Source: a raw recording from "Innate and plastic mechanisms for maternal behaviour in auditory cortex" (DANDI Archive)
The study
The authors image calcium in excitatory or inhibitory neurons of the auditory cortex of female mice while playing tones, recorded pup distress calls, or calls morphed to be faster or slower. They ask how much of the cortex's sensitivity to pup calls is innate, and how experience with pups and oxytocin shape it.

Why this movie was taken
It is one of many recordings, made to follow cortical responses in virgin females before and during co-housing with a mother and litter, with retrieval tested every 12 h. This C57BL/6 female was imaged 48 h before she first retrieved pups. In vivo two-photon imaging of a calcium indicator (type not recorded) in excitatory neurons; a cell brightens as calcium rises with firing. Tempo-morphed pup calls were played, but sound times are not stored. One grey panel: raw frames 30-263 of 859, about 0.26 s apart, 59.14 s in all, 3-frame running mean (0.8 s), light smoothing, fixed contrast, gamma 0.7. Brief events are blurred; motion and bleaching are uncorrected. No scale; orientation may be rotated or mirrored. The excerpt was not chosen for its content and may be uneventful.

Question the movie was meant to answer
Do excitatory neurons in auditory cortex change in brightness during playback of tempo-morphed pup calls, and if so which cells, and when?

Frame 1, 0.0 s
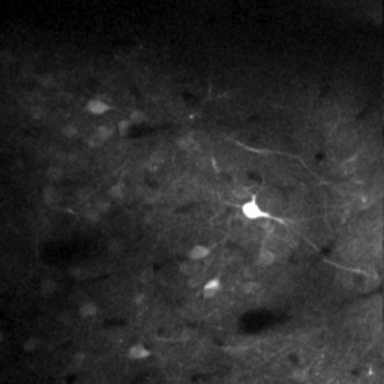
Excitatory neurons of the auditory cortex are being watched here through a calcium indicator. When such a cell fires, voltage-gated channels admit calcium, which binds the indicator; pumps and buffers then clear it over a second or more, so spikes normally appear as a fast rise and slower decay. Thalamic and local excitatory inputs drive these neurons, while unlabelled inhibitory cells limit which respond and for how long. Pup calls come as trains of syllables, and the experiment asks whether this virgin female's neurons, two days before she first retrieves, follow calls whose tempo has been altered.

At the outset most cells are probably near rest: scattered somata stand only slightly above the diffuse neuropil of dendrites and axons, and dark, unlabelled gaps are probably blood vessels. One mid-field neuron is the exception, its soma saturated and its proximal dendrites filled. It could be firing strongly, but heavy indicator expression or chronically raised calcium would look the same, and saturation may hide further rises in its soma. Just left of the large vessel gap, one soma is unevenly filled, a bright cap over a dimmer base, and an upper-left soma also stands out. A single frame cannot separate activity from expression; only a rise and fall within a cell will, and without sound times even that cannot be tied to a call.

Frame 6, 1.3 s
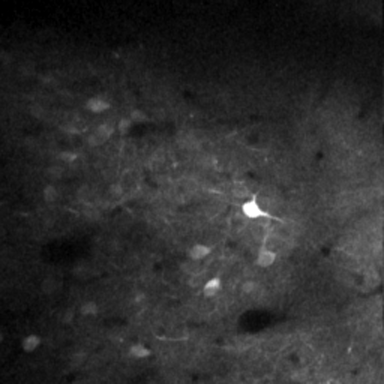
The local network becomes more active within the first second, most broadly in the neuropil, which pools many dendrites and axons (PMC5519560). Neuropil brightness climbs about 15% from 0.5 s, in roughly three quarters of the labelled field. Synaptic input shared by many cells, such as a call or a spontaneous burst of network activity, could do this, and nothing in the movie says which.

Two excitatory neurons rise with it. The rounded soma near the lower-left edge roughly triples by 1.0–1.3 s, and the neuron below the saturated cell starts to brighten together with the dendrite rising from it, as expected if spikes back-propagate from the soma. The long neurites above and beside the saturated neuron fade where they lie, as dendrites or axons that had just been active would. Vessel gaps and most other somata keep their outlines and place, so a change of depth explains little of this.

The saturated soma cannot show a further rise, and the soma just left of the large vessel gap holds roughly steady. The upper-left soma dims slightly, perhaps finishing activity begun before the excerpt.

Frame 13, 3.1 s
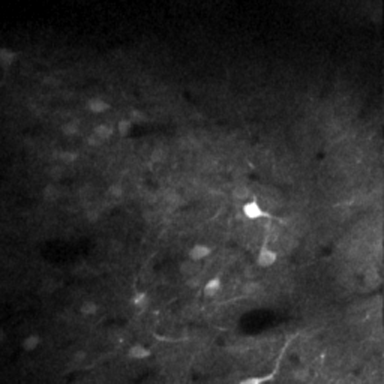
Several excitatory neurons are probably firing in quick succession. The neuron below the saturated cell roughly doubles in brightness with its dendrite by 2.0 s, then both fade in place, the dendrite first. Thin processes have more membrane per volume, so they usually clear calcium sooner than the soma.

The neuron at the lower edge follows: its long, branched dendrite is barely visible at 1.5 s, stands out with the soma by 2.0–2.3 s, and is already dimming at 3.1 s. Back-propagating spikes open calcium channels along such dendrites, and the thin forked end fading before the thick trunk fits clearance. From 2.8 s a small neuron farther left begins to brighten, with a process above it.

The neuropil peaks near 1.5 s and is back down by 3.1 s, so these rises straddle the broadest shared activity so far. Shared input could link them, but their starts are spread over about two seconds, and most somata, which hold their place and shape, do not join. Fine mid-field processes that come and go are probably dendrites or axons of cells outside the plane.

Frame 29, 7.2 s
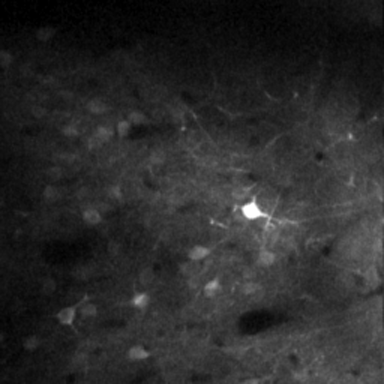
One wave of activity is being cleared while the next begins. The small neuron farther left, faint at 2.8 s, nearly triples with its process and peaks near 4.9 s, which fits a burst. The branched neuron at the lower edge is lost by about 5 s, and the neuron below the saturated cell loses its rising dendrite while its soma fades quickly and then slowly: the ordinary tail of a calcium transient. The soma just left of the large vessel gap also dims by about a quarter.

From 6.4 s a neuron at lower left appears with its soma and several dendrites together, as a burst would light them, and a ring-shaped soma above the left vessel gap starts to rise. The adjoining oval soma hardly changes, so the tissue has not simply come into focus there.

The saturated neuron is not constant: it loses some brightness until about 6.5 s, then recovers within a second as its dendrites fill again. That favours renewed firing over heavy expression alone. Fine neurites spread around it and toward the upper right meanwhile. Several cells starting within about a second could share an input, but no sound time is available to test that.

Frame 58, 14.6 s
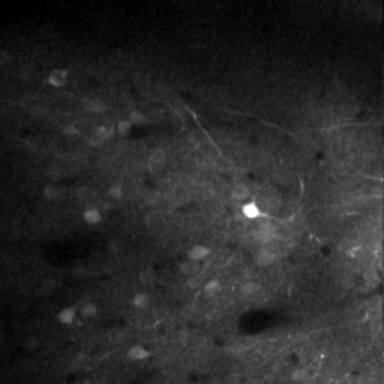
Individual excitatory neurons are firing at separate times, each loading its soma and often its dendrites with calcium. The lower-left neuron climbs to about five times its resting level by 9.7 s, then fades until its dendrites are lost at 14.6 s, while the oval soma touching it hardly changes. The ring-shaped soma above the left vessel gap roughly triples by 8.4 s, rises again near 10.5 s, probably on further spikes, and then declines. The small neuron farther left keeps dimming from its earlier peak. A ring-shaped soma at upper left lights at 13.6 s, peaks within half a second and is already fading at 14.6 s.

The saturated neuron reaches its brightest near 9.5 s and then begins a long decline, which suits the end of a burst. A star of branches below it lights near 11.8 s, probably dendrites of a neuron just out of the plane.

Vessel gaps and many neighbouring somata keep their outlines throughout, so these rises and falls are unlikely to come from drift. Neuropil brightness is modestly raised around 10–12 s. The staggered timing suggests sparse, mostly asynchronous activity, and nothing here ties it to a call.

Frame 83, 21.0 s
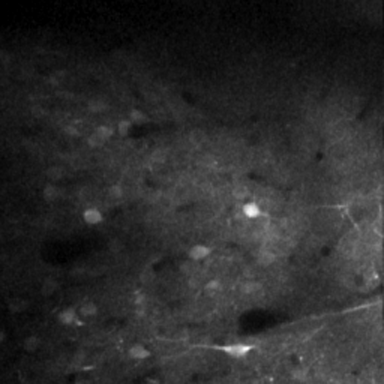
A neuron beneath the large vessel gap has probably begun a strong burst. Its soma is a faint profile until about 20 s, then by 21.0 s it has roughly tripled, with a tapering process on its left lighting as well. A long neurite beside the vessel gap brightens at the same time and on the same time course, so it is probably this neuron's other dendrite. The tissue shifts very slightly around 19–20 s and may add a little, but neighbouring somata change far less than this cell.

The ring-shaped soma above the left vessel gap, fading since its earlier activity, jumps again from 20.5 s, close to the burst beneath the large gap. The upper-left ring-shaped soma fades over 2–3 s, as a single transient should.

The saturated neuron dims steadily and its dendrite weakens, so its brightness was largely calcium that is now being cleared, rather than heavy expression alone. Different neurites light in turn, including a branched one at the right from about 17.9 s, as active dendrites and axons of many cells would. Two somata rising together is not a population response, and no call can be assigned.

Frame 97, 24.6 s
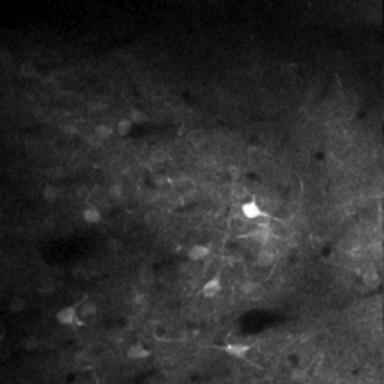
Two excitatory neurons clear calcium from earlier firing, then three others rise almost together. The neuron beneath the large vessel gap peaks at about 21.5 s and declines in place, its long neurite beside the gap fading by 22.8 s, well before the soma, as thin processes usually do. The ring-shaped soma above the left vessel gap also peaks at about 21.5 s and dims.

From 23.3 s the star of branches below the saturated neuron lights again. Within about half a second around 24.1–24.6 s the saturated neuron jumps back to near its first brightness with its dendrites refilled, the neuron just left of the large vessel gap nearly doubles and shows a ring around a darker nucleus with an apical dendrite, and the lower-left neuron brightens with its processes. Bursts that back-propagate into dendrites fit this, because most other somata hold steady.

Neuropil brightness rises about 10% at the same moment, so these three may share an input, from a call or from spontaneous network activity. A short process near the neuron beneath the gap also appears, toward its lower right, perhaps from another cell. Without sound times the joint rise cannot be called a response.

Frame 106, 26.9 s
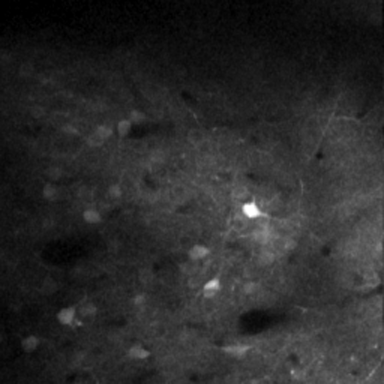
The neuron just left of the large vessel gap completes a calcium transient. Its thick process, running upward past the saturated cell and probably its apical dendrite, is clearest at 25.1–25.3 s and patchy by 26.9 s, while the soma dims only slightly, as expected if the thin dendrite clears calcium sooner. The soma changes from a ring around a dark nucleus to a bright cap over a dimmer base. Unequal clearance between the thick cytoplasm at the apical pole and the rest of the cell could do this; a slight shift in depth could too.

The other cells that rose with it also pass their peaks. The saturated soma is brightest near 25 s and then declines, and the lower-left neuron keeps a raised soma but loses its dendrites. Falling at different rates does not contradict a shared start, since spike number and clearance differ between cells.

The neuron beneath the large vessel gap continues its slow decay. The rounded soma near the lower-left edge roughly doubles at 26.1–26.6 s, on its own, and fine neurites emerge at upper right. Firing has returned to scattered single cells.

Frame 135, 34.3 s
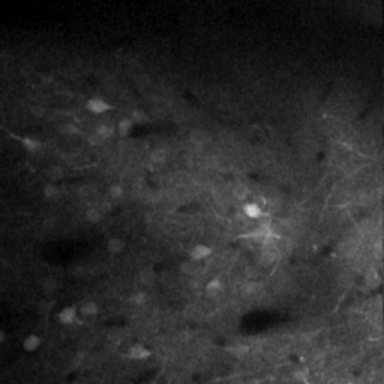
An excitatory neuron at upper left fires strongly. Its soma is barely detectable at 26.9 s, clear at 28.2 s and about four times brighter by 29.7 s, when several dendrites light with it. The dendrites are mostly gone by 31.7 s while the soma fades more slowly, reaching about half of its rise only after some 3.6 s. That order fits faster clearance from thin processes. The rounded somata beside the nearby vessel gap barely change, which argues against refocusing.

Other neurons take their turns: the lower-left cell doubles again with its dendrites at 30.7 s, a small soma beside the left vessel gap roughly doubles at 31.5 s, and the rounded soma near the lower-left edge triples by 32.8 s. The neuron just left of the large vessel gap and the saturated neuron decline steadily, so neither adds much new firing. By 34.3 s the star of branches below the saturated cell lights again, and a neuron near the left edge appears with a process.

Neurites at lower right also come and go. Activity is sparse and staggered, each cell rising alone, with no shared call response evident.

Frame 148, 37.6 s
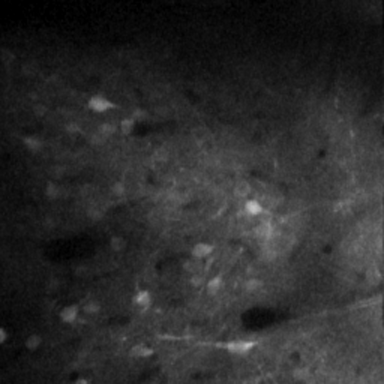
The upper-left neuron fires again. Its soma, which had fallen by about 40% from its earlier peak, climbs back to that level between 34.6 and 35.8 s and then declines. Its long brightness is therefore two transients in succession, not one slow event.

Two more excitatory neurons begin to rise together near the end. The neuron beneath the large vessel gap is faint until 36.6 s, then its soma and long leftward process brighten by 37.6 s, as a burst spreading calcium into a dendrite would. The neurite beside that gap lights on cue, the same pairing as at 21 s, which suggests both belong to this cell. The small neuron farther left also brightens from 36.6 s and gains a short process.

The whole tissue slides sideways slightly near 35 s, but somata and vessel gaps move together and keep their shapes, so this does not account for rises confined to single cells. A beaded neurite at upper right, probably an axon or thin dendrite, peaks near 37.1 s and fades, and the star of branches below the saturated cell dims. The soma just left of the large vessel gap barely changes, so no shared call response is evident.

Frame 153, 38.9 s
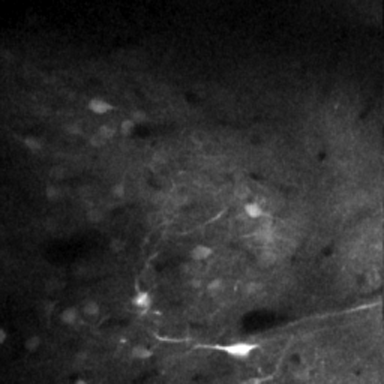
Two excitatory neurons are firing together, strongly enough to fill their dendrites. The neuron beneath the large vessel gap more than doubles within about a second, until its soma saturates and its long leftward process stands out. The small neuron farther left nearly doubles too, and its dendrite, a short stub at 37.6 s, can be followed upward as a curving, branched process by 38.7–38.9 s. Back-propagating spikes open calcium channels along dendrites, and a shared input could drive both cells, although two cells could also coincide by chance.

The tissue does jump sideways at 37.9–38.4 s and then returns, which doubles the leftward process inside the averaging window. That explains brief blur, but not brightness that keeps rising after the tissue is steady again. The neurite beside the vessel gap strengthens with the soma beneath it, as that cell's own dendrite would. At the lower right, the branched dendrite seen near 2–3 s brightens again, so a third neuron, mostly below the field, probably joins. The oval somata hold nearly steady and the upper-left soma keeps declining, so most of the population does not take part.

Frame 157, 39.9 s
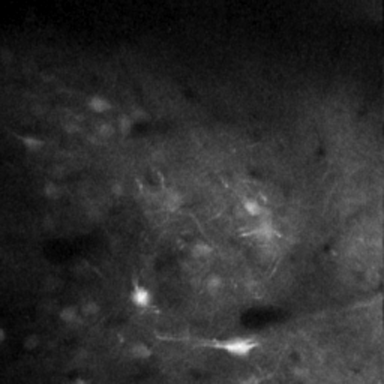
The two bursting neurons now separate: one begins to clear calcium while the other is still gaining it. The neuron beneath the large vessel gap passes its peak at about 39.2 s. Its soma dims a little, and the neurite beside the gap fades faster, as the thinner compartment should; its leftward process dims in the last frame. The small neuron farther left keeps brightening, yet its curving dendrite shrinks back to a stub by the last frame, which suggests that spiking has eased or that part of the dendrite has blurred.

Blur is real here: vessel gaps and somata jump together at 39.9 s, and the soma and several processes look doubled, so the final loss of dendrites should not be read as clearance alone.

Neuropil brightness peaks near 39.4 s as the star of branches below the bright mid-field soma lights again, short neurites emerge farther left, and the left-edge neuron regains its process. Several cells and processes are thus active within about a second of each other. Shared drive is possible, but the rise in the field as a whole is only a few percent and the movement adds to it.

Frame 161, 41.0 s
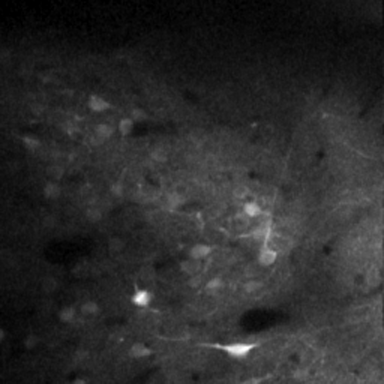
A further excitatory neuron starts to fire as the tissue settles. Processes across the field blur until 40.5 s during a sideways jump, then sharpen. The neuron below the bright mid-field soma emerges at 40.7 s, and by 41.0 s it has a brighter rim and a long, probably apical dendrite rising past that soma. It is the same soma and dendrite that lit together near 2 s, and it has gained more than half of its resting brightness, whereas the oval and rounded somata only regain their earlier level as the blur ends. A burst back-propagating up the dendrite fits better than a new optical section.

The neuron beneath the large vessel gap is past its peak and dimming slowly, with its leftward process and the neurite beside the gap almost gone. The small neuron farther left stays on a bright plateau without its long dendrite, which could reflect continued spiking or slow clearance from a full soma. The left-edge neuron and the short neurites farther left fade.

Cells therefore hand over activity one after another. No shared call response is evident, though the movement would hide a brief one.

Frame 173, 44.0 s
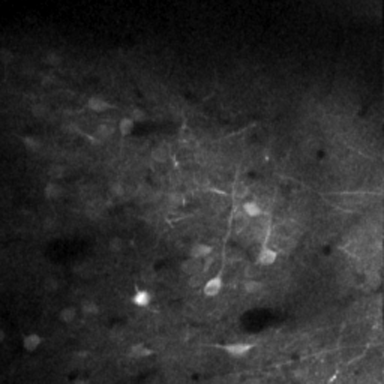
Two excitatory neurons are firing, with calcium entering both the soma and the apical dendrite. The soma just left of the large vessel gap is dim but visible in place through 43.5 s. By 44.0 s it is a bright rim around a dark nucleus, nearly twice as bright, with a long dendrite lit above it, the same dendrite it showed near 25 s. Nearby somata and vessel gaps hold their outlines, so a burst that back-propagated up the dendrite fits better than refocusing. The rim appears because the indicator is largely excluded from the nucleus.

The neuron below the bright mid-field soma peaks with its dendrite at 41.5 s, more than twice its resting level, loses half of that rise in little over a second, and climbs again at 44.0 s: one transient followed by renewed firing.

The neuron beneath the vessel gap continues its decay in place. The small neuron farther left reaches its highest level near 42.2 s and then turns down. The rounded soma near the lower-left edge more than doubles from 43 s, and neurites at right and lower right light from about 42–43 s. Activity is mostly staggered, and no call response can be assigned.

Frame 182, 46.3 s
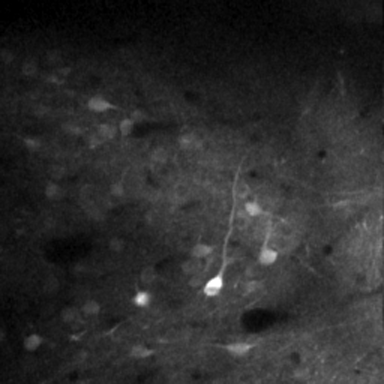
Two neighbouring excitatory neurons fire almost together, in the movie's strongest paired transient so far. By 44.5 s the neuron just left of the large vessel gap has a saturated soma rim and a bright apical dendrite, while the neuron below the bright mid-field soma lights its own soma, apical dendrite and side processes. Nearby oval and rounded somata hold steady, so spikes back-propagating into the dendrites fit better than refocusing.

The second neuron then loses half of its rise in place over about 1.5 s, with most of its processes, as expected when firing stops and calcium is cleared. The first neuron's dendrite fades at a similar pace, but its soma stays saturated, which may hide a partial fall or reflect continued firing.

Shared input, perhaps a call, could drive both, but most somata do not join. Others follow on their own schedules: the upper-left neuron rises again by about 45.6 s and the rounded soma near the lower-left edge by 45.8 s, while the small neuron farther left and the neuron beneath the gap keep fading. Long neurites at right dim and short ones light at lower left, as separate active processes would.

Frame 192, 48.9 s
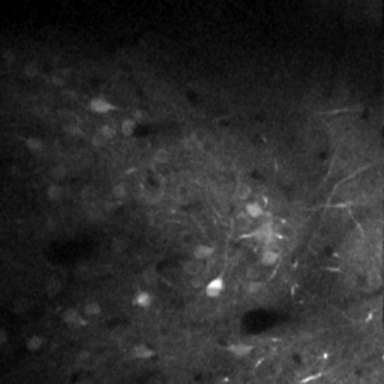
Calcium is being cleared from the neuron just left of the large vessel gap. Its apical dendrite fades in place over the whole interval, and its saturated soma leaves its plateau near 48 s, becoming a bright cap over a dimmer base. The same ring-to-cap change followed this cell's burst near 25 s, so it probably belongs to the cell: the thick cytoplasm at the base of the dendrite stays brightest as the rest dims. The neuron below the bright mid-field soma dims too, and its apical dendrite is lost by about 48.1 s.

A new set of processes then becomes active. Neurites at lower right brighten from 47.6 s, lifting the neuropil there by about a quarter, the star of branches between the two mid-field somata lights from 48.1 s as it has several times before, and long neurites at upper right follow by 48.9 s. Input shared by many dendrites or axons could do this. The tissue slides sideways slightly, yet vessel gaps and quiet somata keep their shape, so a change of depth is the weaker explanation.

The upper-left neuron adds a small rise near 47.9 s. Most somata do not brighten, and no call response can be assigned.

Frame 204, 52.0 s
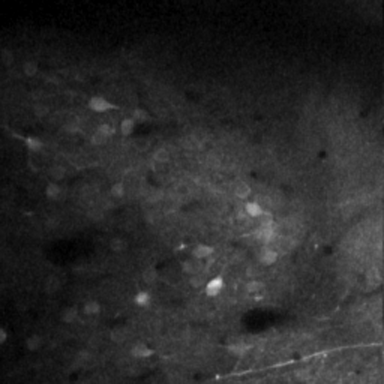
The recently active processes are clearing their calcium, while a few others start. The long neurites at upper right and the star of branches in mid-field fade together over about 1.5 s, and the raised neuropil at lower right subsides over the same interval. A branched process at the right edge comes and goes around 50.4–51.5 s. A long, smooth neurite along the lower right emerges from about 50.9 s and strengthens to 52.0 s; spikes invade such a process in milliseconds, so this slow climb suggests calcium building up over repeated spikes.

The neuron just left of the large vessel gap loses all but a stub of its apical dendrite, and its soma falls by about a fifth, still bright but steadily clearing. Its dendrite therefore emptied several seconds before its soma. The neuron below the bright mid-field soma and the small neuron farther left continue their own slow declines.

The left-edge neuron brightens with its process from about 51 s, a modest transient of its own. Quiet somata hold steady and the tissue is still, so depth drift contributes little here. No shared call response appears.

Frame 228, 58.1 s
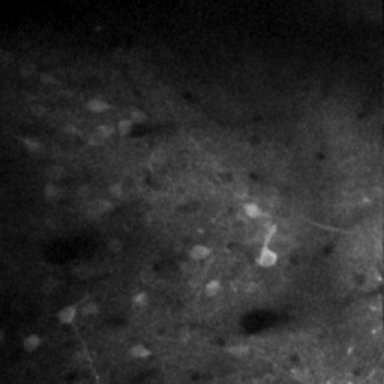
The neuron below the bright mid-field soma has probably fired again, though a small shift of the tissue helps to expose it. Its soma is a dim disc until 57.6 s. By 58.1 s it has nearly doubled, with a bright rim around a darker nucleus and a thick dendrite. A short segment along the course of that dendrite is already bright from 55.0 s and strongest near 56.4 s. It could be a local dendritic calcium event preceding somatic firing, but it lights with a branch crossing it, so a process of another cell is at least as likely.

Two other neurons join within about a second. The lower-left neuron more than doubles from 56.6 s with long processes, and the rounded soma near the lower-left edge doubles by 58.1 s. Shared input could recruit all three. Yet vessel gaps and somata also shift slightly from about 57.3 s, and this dendrite looks thicker and shorter than in the cell's earlier bursts, so depth may contribute.

The long lower-right neurite is gone by 54.0 s, as after a transient. The neuron left of the large vessel gap dims gradually, consistent with slow clearance. Most somata barely change, so no call response can be assigned.

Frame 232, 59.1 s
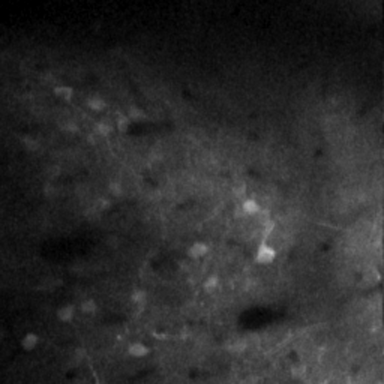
The latest burst peaks as the tissue begins to move again. The neuron below the bright mid-field soma is brightest at about 58.6 s, its rim around a darker nucleus filling in, and then starts to dim along with its apical dendrite. A faint basal process shows briefly. Early clearance after firing would dim the dendrite first, but movement in the last half second blurs this judgement.

The lower-left neuron dims within half a second and loses its upper process, while the rounded soma near the lower-left edge stays raised. Cells that rose within about a second of one another thus decline differently, which spike number or clearance could explain without excluding a shared start. The soma left of the large vessel gap dims quickly, faster than its earlier slow decay, so part of that loss is probably displacement. A cup-shaped soma emerges at upper left and neurites appear below the gap as somata and vessel gaps shift together by 59.1 s.

Across the excerpt, excitatory neurons have fired in clear, sparse transients, the pair at 44–46 s being the strongest near-synchronous case; without sound times, no neuron can be called call-responsive.

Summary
Excitatory neurons of the auditory cortex fire here in sparse, repeated calcium transients. At least a dozen somata rise two- to fivefold within about a second or two, then fade in place over one to several seconds, while quiet somata between them stay within about 10–20%. Each active soma lights with its own dendrites, and thin dendrites clear first: the neuron just left of the large vessel gap empties its apical dendrite several seconds before its soma. The tissue slides sideways near 35, 38, 40, 47 and 58–59 s, but drift in depth explains little of the rest.

The initially saturated mid-field neuron rose again near 7–9 s and 24–25 s, then decayed to a steady lower level. The neuron beneath the large vessel gap fired near 21 s and 38–39 s, each time filling the same two dendrites. The early "pair" beside that gap is one unevenly filled neuron.

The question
Partly. Many excitatory neurons clearly change in brightness, but sound times are missing, so no change can be tied to a call. The neuron below the saturated soma rises near 2, 41.5, 44.8 and 58.6 s; the one left of the vessel gap near 24.8 and 45 s; the one beneath the gap near 21.5 and 39 s; the small neuron farther left near 4.9 and 37–42 s; the lower-left neuron most strongly near 9.7 and 30.7 s; the upper-left neuron near 29.7 and 35.8 s. Most somata rise at different times, and coincidences are about as frequent as chance predicts, though with so few events that test is weak. The broadest shared change is in the neuropil: about 15% at 0.5–1.5 s across most of the field and about 10% near 24.6 s. No regular rhythm that could mark playback was detected, but a weak one could be missed. Playback times and repeated trials would settle it.

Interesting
1. Two neighbours rose within about a second at 44–45 s; one lost half its rise in 1.5 s, the other in more than 6 s, partly because it saturated. This could mean shared input with different spike numbers. Confidence: high for firing, low for shared drive. Test: correlate the pair over repeated calls and silence.

2. Neuropil rose across most of the field at 0.5–1.5 s while only a few somata joined. Many afferent axons or dendrites may be driven without most local somata spiking. Confidence: moderate for the rise, low for a call as its cause. Test: align neuropil to call onsets, with a calcium-independent marker for movement.

3. The initially saturated neuron lost more than half its brightness after its last rise near 25 s, so prolonged firing rather than heavy expression alone made it bright. Its remaining glow still exceeds its surround. Confidence: moderate, as early saturation hides its true peak. Test: examine earlier frames, and check nuclear indicator filling, which is linked to weaker responses (PMC9699699).

